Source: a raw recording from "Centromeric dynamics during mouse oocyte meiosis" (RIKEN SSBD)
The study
Confocal time-lapses of mouse oocytes in meiosis, on SUMO, PIAS ligases, Sgo2 and PP2A at centromeres, and on centromeric cohesion.

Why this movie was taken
It is one of several recordings of oocytes expressing mNeonGreen-CENP-C, from Sgo2-/- or Sgo2+/+ animals, apparently for comparing the two genotypes. This oocyte is Sgo2-/-. Left panel: fluorescence, a maximum projection of 21 planes 1.2 µm apart, so depth is lost and signals at different heights can overlap. Green is mNeonGreen-CENP-C, which targets kinetochores; magenta is not named for this set and is probably H2B-mCherry (chromosomes). Right panel: transmitted light, middle plane only. Field 30 µm, 0.068 µm per pixel. 398 frames about 1.81 min apart, 0 to 716.7 min from the start of recording; the meiotic stage at the first frame is not recorded. Jumps of the whole field are probably microscope re-centring. Images are smoothed, gamma 0.8, with fixed contrast per channel for this movie alone; bleaching is uncorrected, so brightness should not be compared between movies.

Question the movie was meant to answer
In an oocyte without Sgo2, how are the chromosomes and their kinetochore signals arranged, and does this change over about 12 h?

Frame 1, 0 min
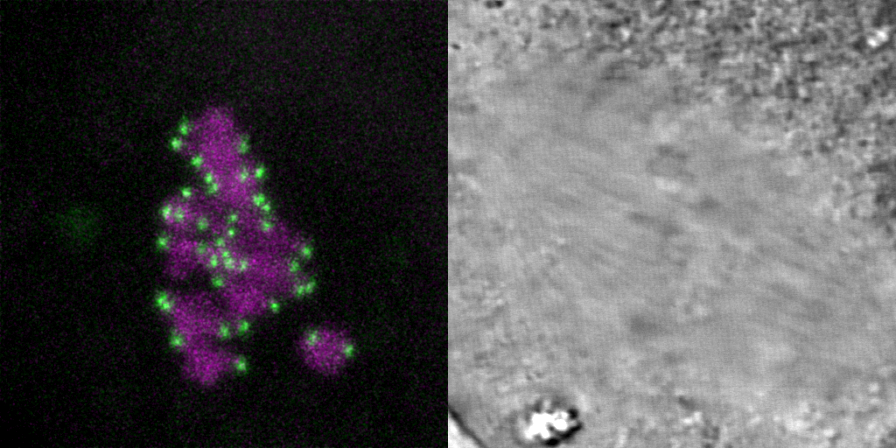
This mouse oocyte is probably in late prometaphase or metaphase I, with most of its chromosomes gathered at the spindle equator. In transmitted light the spindle excludes cytoplasmic granules and shows faint fibres, and the chromatin (probably H2B-mCherry) forms an irregular band across them.

A mouse oocyte in meiosis I normally holds 20 bivalents, homologue pairs joined by crossovers and by cohesin along their arms. Each homologue's two sister kinetochores act as one unit and attach to one pole. I count roughly forty CENP-C foci, many flanking the chromatin, which fits largely intact bivalents, although overlap in the projection makes the count approximate. Foci within the mass may be tilted bivalents or chromosomes at other depths. One chromatin body lies apart from the band with a focus on each of two opposite sides, probably an unaligned bivalent, though a univalent with split sister kinetochores cannot be excluded.

At anaphase I separase cuts Rec8 cohesin on the arms. From other work, Sgo2 recruits PP2A to keep pericentromeric Rec8 dephosphorylated and uncut, so sisters stay joined until meiosis II. Sgo2 also influences attachment correction and checkpoint silencing. The recording can show whether chromosomes align and separate without it, and whether sister centromeres then lose their pairing.

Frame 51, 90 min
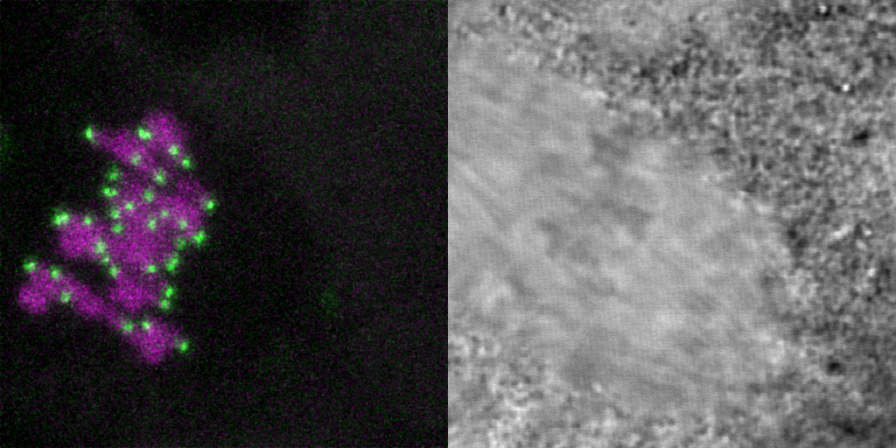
The oocyte stays in meiosis I without starting anaphase, and the pull on its bivalents along the spindle rises and falls. From about 25–31 min many are drawn into elongated bars parallel to the fibres, with CENP-C foci at opposite ends, as expected when homologous kinetochores are pulled toward opposite poles while arm cohesion and crossovers hold. Bars form nearly parallel rows again at about 60 min. Over the whole interval the kinetochores hardly change their spread along the spindle, so this is fluctuating tension, with little net alignment. At 90 min the rows are less even, and chromatin at one end of the band lies further toward one pole.

The separate chromosome shuttles beside the band. It comes within 1 µm in projection at about 38–43 min, lies 2–3 µm off at 54–65 min, touches near 70 min, is off again at 76–81 min and touches the band's end from about 87 min. Throughout, it keeps two foci roughly 3 µm apart, favouring a bioriented bivalent beside the plate, though projection cannot prove it has joined. From about 60 min the fibres and polar haze also begin to turn, by roughly 15°.

In other work, oocytes without Sgo2 have overstretched bivalents through reduced MCAK at kinetochores [PMC3816256]; this could contribute here, but needs control oocytes. Some foci are close doublets, either sisters or overlapping neighbours.

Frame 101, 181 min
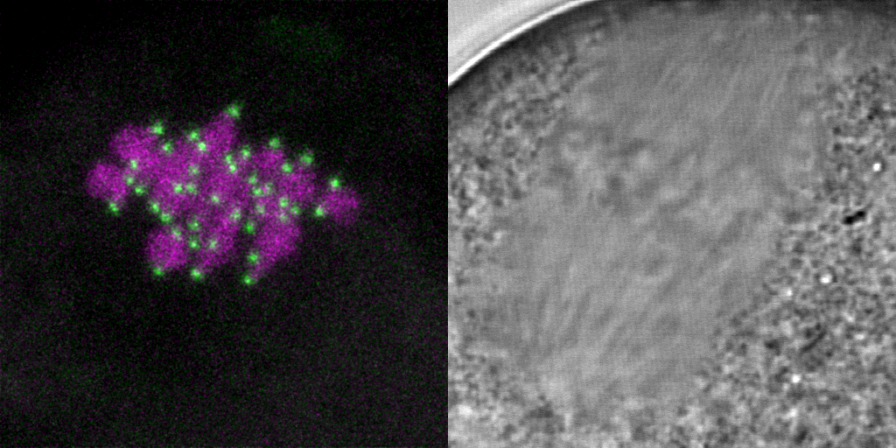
The oocyte remains in meiosis I, with homologues under opposing pull and no anaphase, while its whole spindle turns. Fibres rotate by roughly 85° with the chromosome band, and faint CENP-C-channel haze about 12–13 µm from the band swings with the axis, so it probably marks a pole. The cell edge is now visible, and the fibres change from steeply inclined to the nearest edge (about 70° at 119 min) to about 30° at 181 min. Rolling of the oocyte alone would carry edge and spindle together, so at least part of this is probably the spindle turning inside the cell, unless a different stretch of cortex has come into view.

Alignment improves, then slips. At about 106–128 min a file of chromosomes at one end of the band lies shifted toward one pole, set off by a clear slit, and by 130–135 min it has rejoined. Bivalents line up best at 135 min, with many CENP-C foci flanking both sides of a compact band; by 166 min several chromosomes stretch poleward, and by 181 min the mass is compact but ragged. This suggests attachments still tug unevenly, without lasting separation of homologues. Round chromatin bodies bulge outward at the band's ends while their foci face the spindle, as expected for telocentric mouse chromosomes. Whether Sgo2 loss causes the uneven alignment needs control oocytes.

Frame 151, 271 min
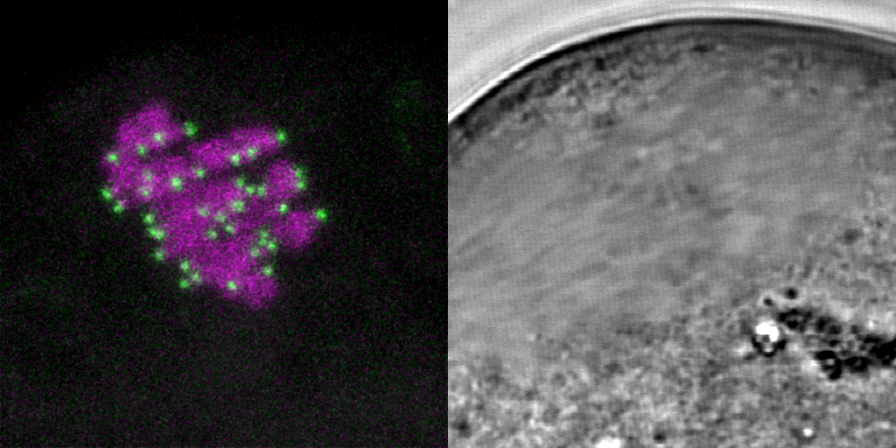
The oocyte is still in meiosis I: homologues remain under opposing pull, with no sustained anaphase separation. Around 195 min the pull along the spindle is strongest. The bivalents are drawn into parallel bars, and a narrow chromatin bridge links one body displaced poleward to the band. By 211 min the chromosomes are compact again. If the bridge is one bivalent, its crossovers and arm cohesin held and it recoiled, though overlapping neighbours could mimic it. From then to 271 min the plate stays ragged, with bodies protruding on both sides, so alignment fluctuates rather than steadily improving.

CENP-C foci at the pole-facing ends often appear as close doublets, probably sister kinetochores resolved but still near each other; no lasting sister separation can be traced.

Fibres turn roughly another 40°, almost all before 211 min, and then hold steady within about 10° of parallel to the adjacent cortex. The cell edge also changes direction in the same sense, so oocyte rolling probably contributes. But the spindle's angle to the edge still falls, from about 30° at 181 min to under 10°, so the spindle probably also turned relative to the cortex. The plate stays about 12–14 µm from the edge.

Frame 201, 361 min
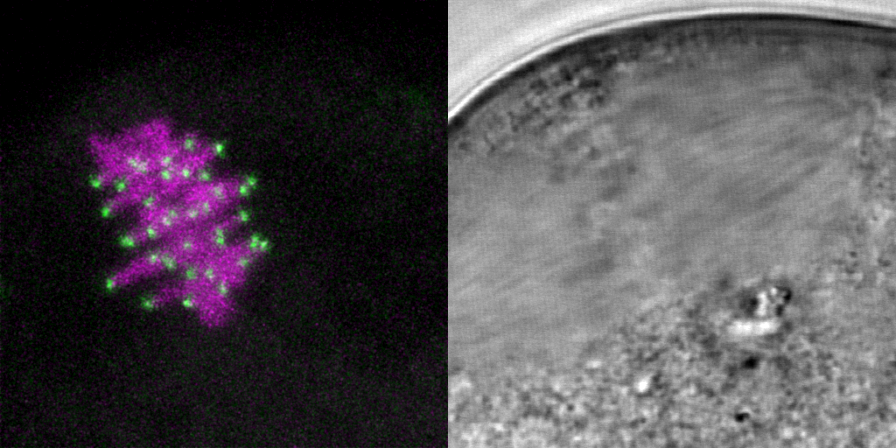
The oocyte stays in meiosis I and, toward the end of this interval, its bivalents congress into a tighter plate. Until about 316 min the plate remains ragged. Round chromatin bodies protrude toward either pole with CENP-C foci leading, and the one furthest out at 316 min is back against the mass by 330 min, so displaced chromosomes are being brought back rather than lost.

From then on the bulky protrusions are drawn in. The chromatin shortens along the spindle from roughly 14 µm around 271–316 min to about 12 µm at 361 min, and the kinetochores spread less along the axis, while the band becomes slightly longer across it. Its pole-facing edges now taper to points at CENP-C foci. Narrowing along the axis with a point at each kinetochore fits stronger, better balanced opposing pull on bioriented bivalents, that is, late congression toward metaphase. It is the opposite of anaphase, in which homologues would move apart, and no gap divides the mass. In other work, loss of Sgo2 delays biorientation [PMC3816256], but whether this congression is late cannot be judged without knowing when meiosis resumed.

Some edge foci remain close doublets, without clear sister separation. The spindle axis hardly turns, so the earlier rotation has largely stopped.

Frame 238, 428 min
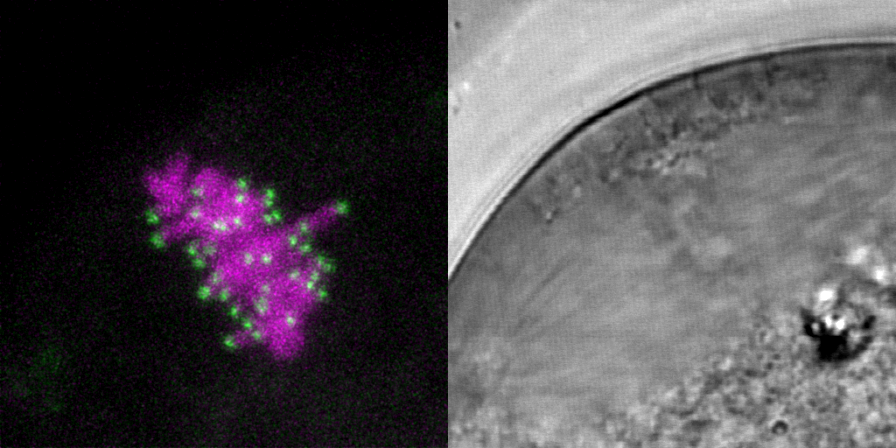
The oocyte is still holding its homologues together in meiosis I, now in a plate that stays tight. The tightening seen at 361 min lasts: the chromatin keeps to about 12 µm along the spindle, against 14 µm before 316 min, and the bulky protrusions do not return. This is best read as congression of most bivalents to a metaphase plate. No gap has opened between two chromosome sets, although mouse homologues usually part within minutes once separase has cut enough arm cohesin.

Within this plate, the spindle still pulls individual chromosomes out of line. The protrusions are now mostly thin arms led by a CENP-C focus, extending toward one pole or the other from different parts of the plate at 383, 394 and 406 min. By 428 min one thin arm reaches about 3 µm beyond its neighbours yet stays joined to the mass. This fits bivalents stretched at their centromeres while crossovers and arm cohesin hold, though a mis-attached univalent would look similar in projection.

Most other foci line both plate edges, some as close doublets without clear sister separation. Faint haze far out on the spindle axis probably marks poles, so the spindle remains bipolar. Since the meiotic start time is unknown, a delay cannot be judged.

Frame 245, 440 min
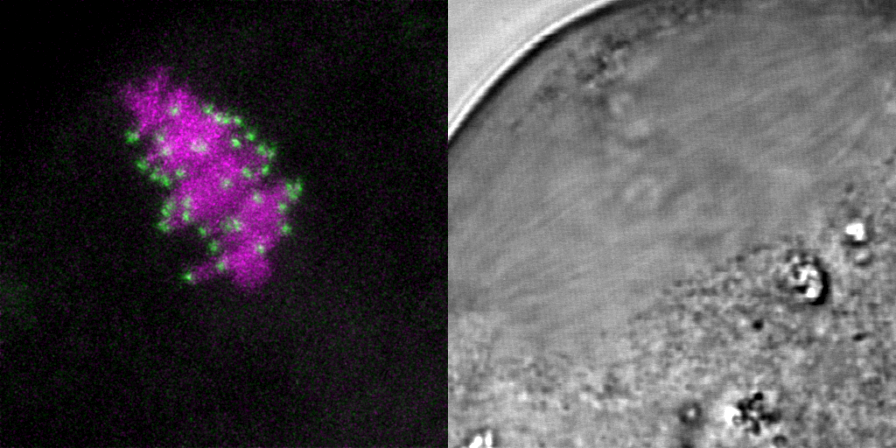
The oocyte remains in metaphase I, and the chromosome that was pulled furthest out of line has snapped back. Its thin arm, led by a CENP-C focus, is still fully extended at 430 min. It is clearly shorter by 431 min, and by 433 min the focus lies nearly in line with its neighbours, a return of about 3 µm within two frame intervals. This favours a bivalent whose crossovers and remaining arm cohesin act as an elastic tether, recoiling when its kinetochore microtubules probably lengthened or let go. Congression of a univalent is a weaker alternative.

At 433 min foci line both plate edges most evenly, but from 437 min the bivalents form uneven bars again. Another arm, at the end of the plate and facing the opposite pole, shortens and then stretches out again, its leading focus about 2 µm beyond the next by 440 min. Alignment therefore fluctuates over minutes, with no gap between homologues and no clear separation of sister foci.

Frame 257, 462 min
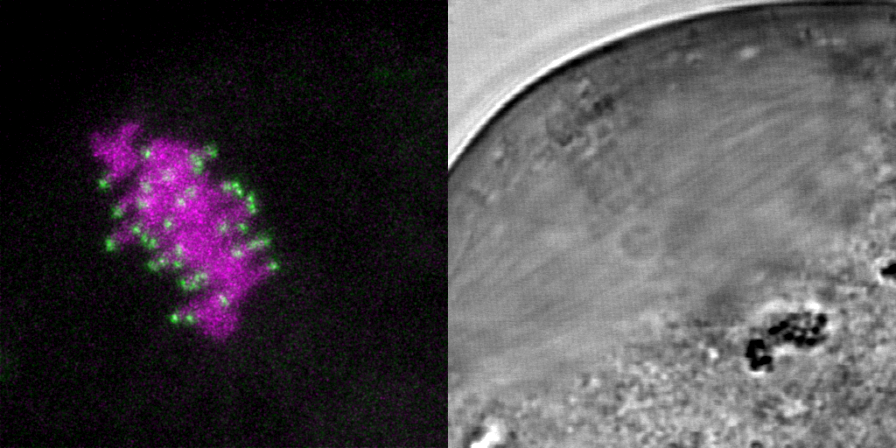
The oocyte remains in metaphase I, and the second stretched chromosome also returns toward the plate. Its CENP-C-led arm reaches furthest at about 444–448 min, roughly 3.5 µm from the nearest focus in the mass, and is still drawn out at 455 min. By 459 min it has largely retracted. A second recoil, toward the opposite side from the first, supports tension held by tethered homologues rather than one defective chromosome, though a univalent in projection is not excluded.

As this arm shortens, a kinetochore at the same end of the plate leads a tapered arm toward the other pole, clearest at 459 min and still visible at 462 min. Pulling therefore shifts between chromosomes and poles within minutes, probably as kinetochore microtubules change length.

Two foci about 1 µm apart now sit where the retracted arm was. They could be sisters, but an extra focus came and went along this arm earlier, so neighbouring kinetochores are equally likely. No gap opens across the plate.

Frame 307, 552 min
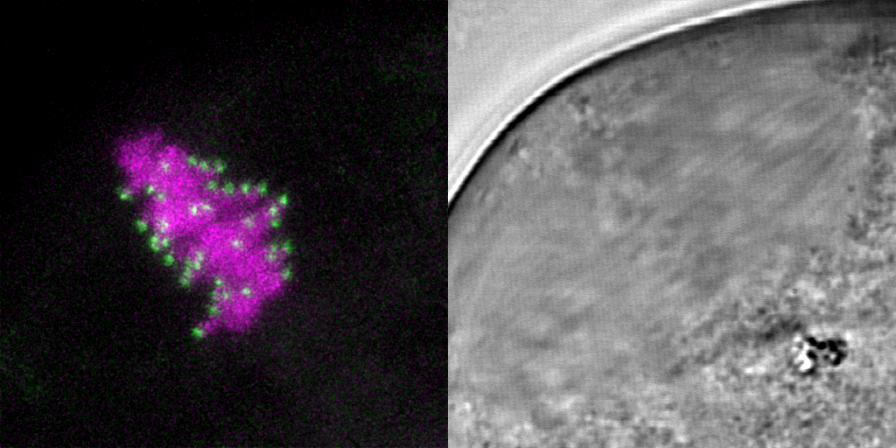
The oocyte still has not entered anaphase, and its bivalents now form the tightest plate so far: the chromatin spans only about 10 µm along the spindle, against 14 µm at 271–316 min, with CENP-C foci along both edges. The kinetochores thus keep a net balanced pull for the whole interval, though they keep tugging individual bivalents out of line.

The arm that had retracted by 459 min is apparently drawn out again from the same end of the plate. Its CENP-C focus moves out from about 467 min, is furthest near 486 min, drops back by about 2 µm by 491 min, is out again at 504 min, lies closer in at 514–538 min and extends once more by 552 min. Toward the opposite pole, a broader chromatin projection reaches several micrometres at 522 min, and the edge is nearly even by 538 min. The pull is therefore recurrent and reversible, as tethered bivalents would show. The slits between chromatin bars run along the spindle and separate neighbouring chromosomes, not homologues.

A band has lain at the equator for over 9 h, but the tight plate is only about 3 h old, so delay or arrest is plausible rather than shown. Persistent checkpoint signalling could hold separase inactive; in other work, Sgo2 loss impairs checkpoint silencing [PMC3816256], but imaging stress is an alternative. Sister foci show no clear separation, which does not test Sgo2's protective role, since that matters once separase acts.

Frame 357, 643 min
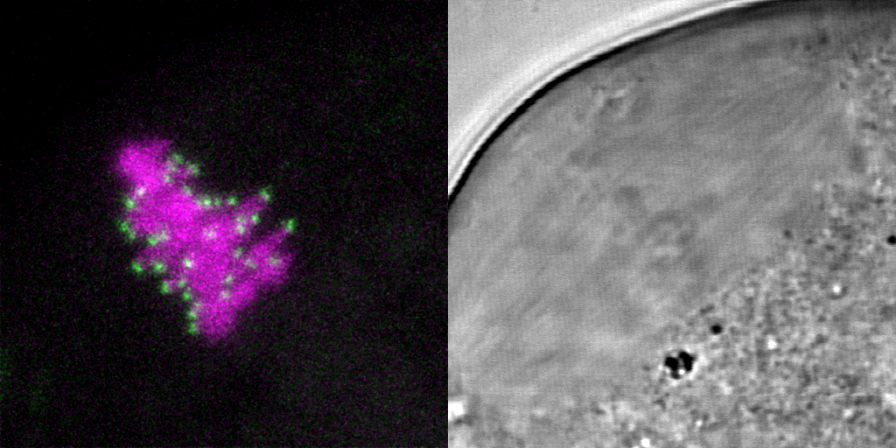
The oocyte remains in metaphase I, and its kinetochores still pull bivalents toward one pole and then the other. At 567 min a thin chromatin arm led by a CENP-C focus reaches about 3 µm beyond the nearest focus, from the same end of the plate as the arm at 552 min but toward the opposite pole; that earlier arm has drawn in. By 583 min the new arm is shorter and foci protrude again on the first side. This see-saw could be one intact bivalent shifting between poles, or different neighbours, since identity cannot be followed across these gaps.

From 598 to 612 min foci line both plate edges more evenly, but by 643 min two tapered arms point toward one pole. These are local excursions: the plate as a whole stays tight, about 10 µm along the spindle, and no gap parts the homologues.

Chromosomes have now been gathered at the equator for over 10.5 h, the last four to five in this tight plate, within a fibrous spindle that keeps its orientation. This strengthens the case for delay or arrest, without showing that Sgo2 loss causes it. Close doublets persist, with no clear sister separation.

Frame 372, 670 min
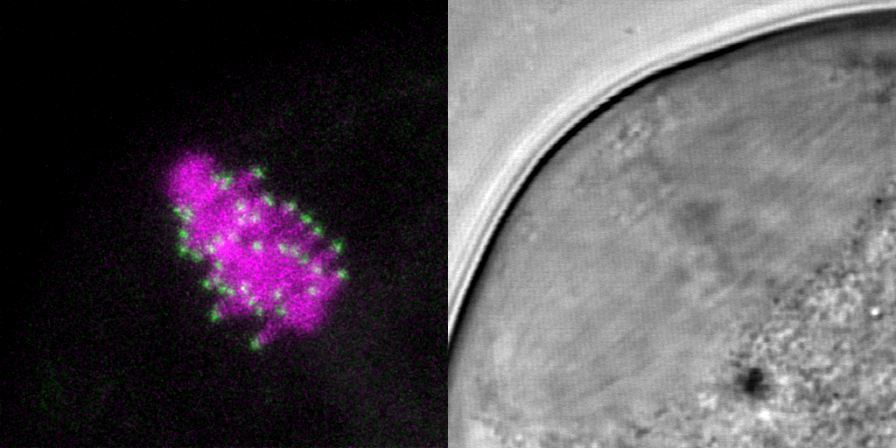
The oocyte remains in metaphase I, with its kinetochores still pulling bivalents unevenly and the pull again changing sides. The two tapered arms seen at 643 min are shorter by 646 min, but from 652 to 661 min a group of neighbouring bivalents is drawn toward that same pole with CENP-C foci at its tips. By 664 min chromatin arms reach toward the opposite pole too, and by 670 min foci line the first side almost evenly, while one thin arm on the other side carries its focus nearly 3 µm from the nearest one.

Because several neighbours shift together, the pull probably reflects fluctuating forces in a shared part of the spindle as well as single kinetochores, though projection could group chromosomes at different depths. The retractions still fit bivalents held by crossovers and arm cohesin.

No gap parts the homologues after more than 11 h, and no sister foci clearly separate, so the probable delay or arrest continues.

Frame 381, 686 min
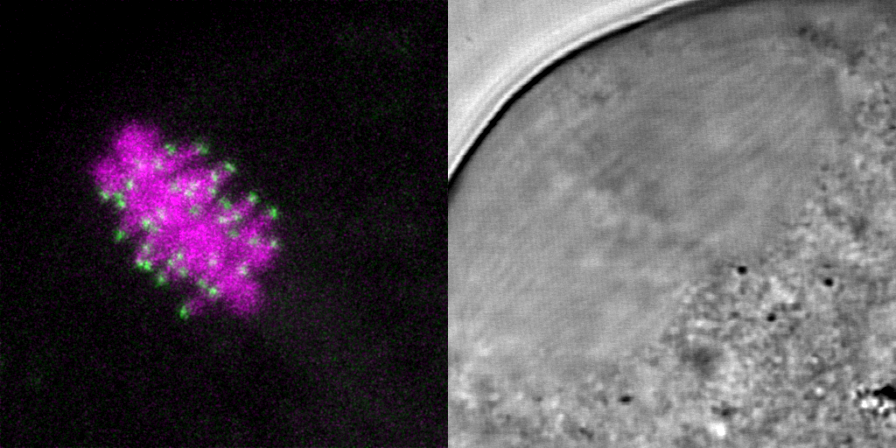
The oocyte remains in metaphase I, and single kinetochores at opposite ends of the plate now stretch and release their bivalents on separate schedules. The thin arm seen at 670 min is longest at 672 min, with its CENP-C focus at the tip, then shortens markedly by 675 min. It draws out again toward the same pole by 681 min and is only partly shortened at 686 min. At the other end, an arm facing the opposite pole extends between 670 and 675 min, stays out through 682 min, then nearly falls back into line by 686 min.

Because these two arms do not move together, local changes at each kinetochore's microtubules probably matter here, alongside the shared forces suggested at 670 min. Repeated shortening within about 3 min again fits elastic tethering by crossovers and arm cohesin.

The remaining bivalents form bars along a spindle whose orientation barely changes. No gap parts the homologues, and close doublets show no clear sister separation, so the probable delay or arrest continues.

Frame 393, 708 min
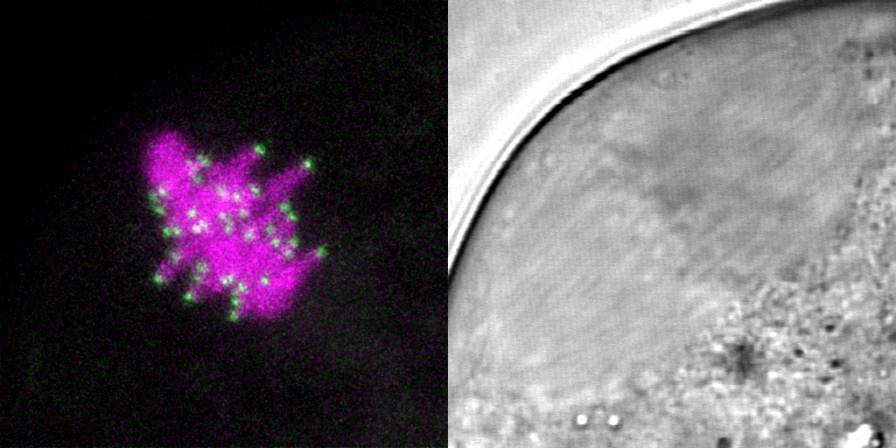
The oocyte remains in metaphase I, and the strongest pull on its bivalents again passes from one side of the plate to the other. The thin arm that was only partly shortened at 686 min draws out once more, reaching furthest at about 693 min with its CENP-C focus at the tip, and is clearly shorter by 700 min. Foci on the opposite side form a fairly smooth edge at 700 min, but by 704 min two chromatin arms project there. By 708 min one carries its focus about 3 µm from the nearest other, and another kinetochore leads a tapered arm at the plate's end.

These alternating extensions fit kinetochore microtubules changing their pull on bivalents still tethered by crossovers and arm cohesin, though overlap prevents matching the two kinetochores of each bivalent. No gap parts the homologues nearly 12 h in, and no sister foci clearly separate. Probable delay or arrest therefore persists, leaving Sgo2's protective role at anaphase untested here.

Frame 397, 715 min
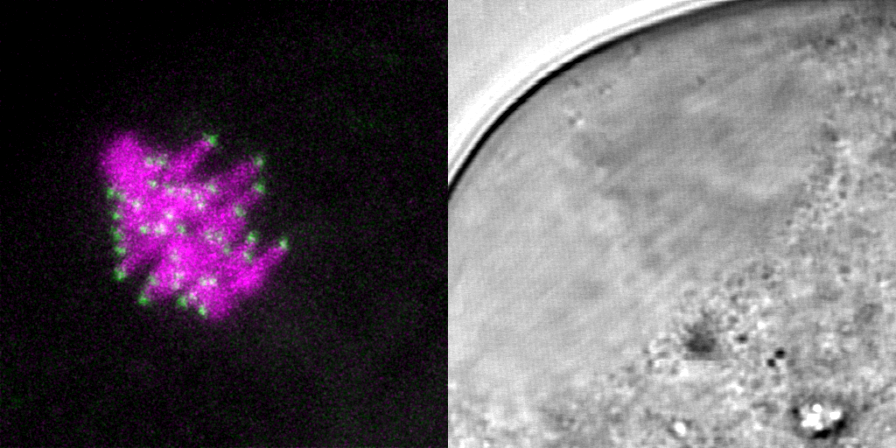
The oocyte is still in metaphase I as the recording nears its end, with kinetochore pull again redistributed among its bivalents. The arm whose CENP-C focus stood about 3 µm out at 708 min draws in by 709 min, another recoil within one frame interval, then lengthens again by 715 min beside a neighbour. Meanwhile the arm at the plate's end becomes longest at 709–711 min and shortens modestly by 715 min. On the opposite side, foci gather into a nearly even row. The chromatin forms parallel bars along the fibres, fitting bivalents under tension along a bipolar spindle, still tethered by crossovers and arm cohesin.

Over nearly 12 h without Sgo2, then, bivalents gathered at the equator, congressed into a tight plate only after about 316–428 min, and held it while single arms stretched and recoiled. The plate is now slightly looser, about 12 µm along the spindle against 10 µm at 462–552 min, because more arms are out at once. Homologues never parted, and close doublets remain without clear sister separation. This supports delay or arrest, but cannot attribute it to Sgo2 loss. Without anaphase, centromeric cohesin protection remains untested.

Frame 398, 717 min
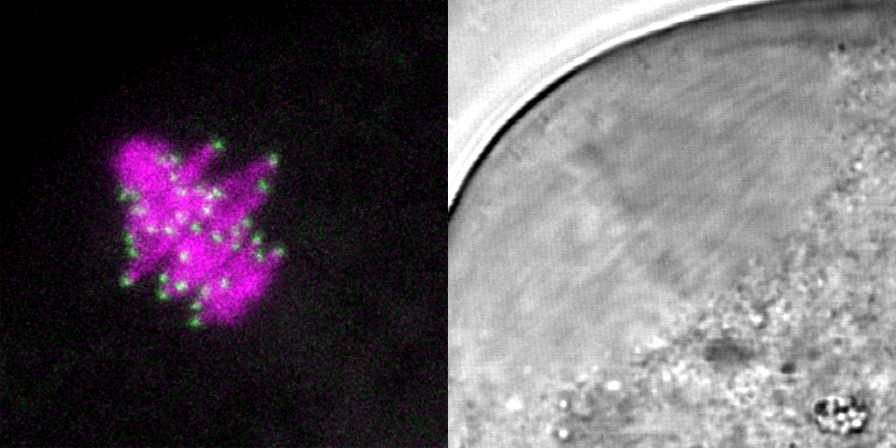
The oocyte ends the recording in metaphase I, its kinetochores still shifting individual bivalents by up to about 1 µm within one frame interval. Allowing for a common drift of the chromosomes, the arm at the plate's end shortens again, its CENP-C focus drawing back toward its neighbours. On the same side, the arm that was lengthening at 715 min extends slightly further. The nearly even row of foci facing the opposite pole becomes less regular: some foci apparently move inward while one at the plate's end lies further out, though overlap makes matching them uncertain.

These opposing movements on one side again fit local changes at kinetochore microtubules, with the bivalents probably still tethered by crossovers and arm cohesin. The spindle keeps its orientation, no gap parts the homologues and no sister pair clearly separates. The final frame therefore offers no sign of anaphase, and the outcome of cohesin cleavage without Sgo2 remains unseen.

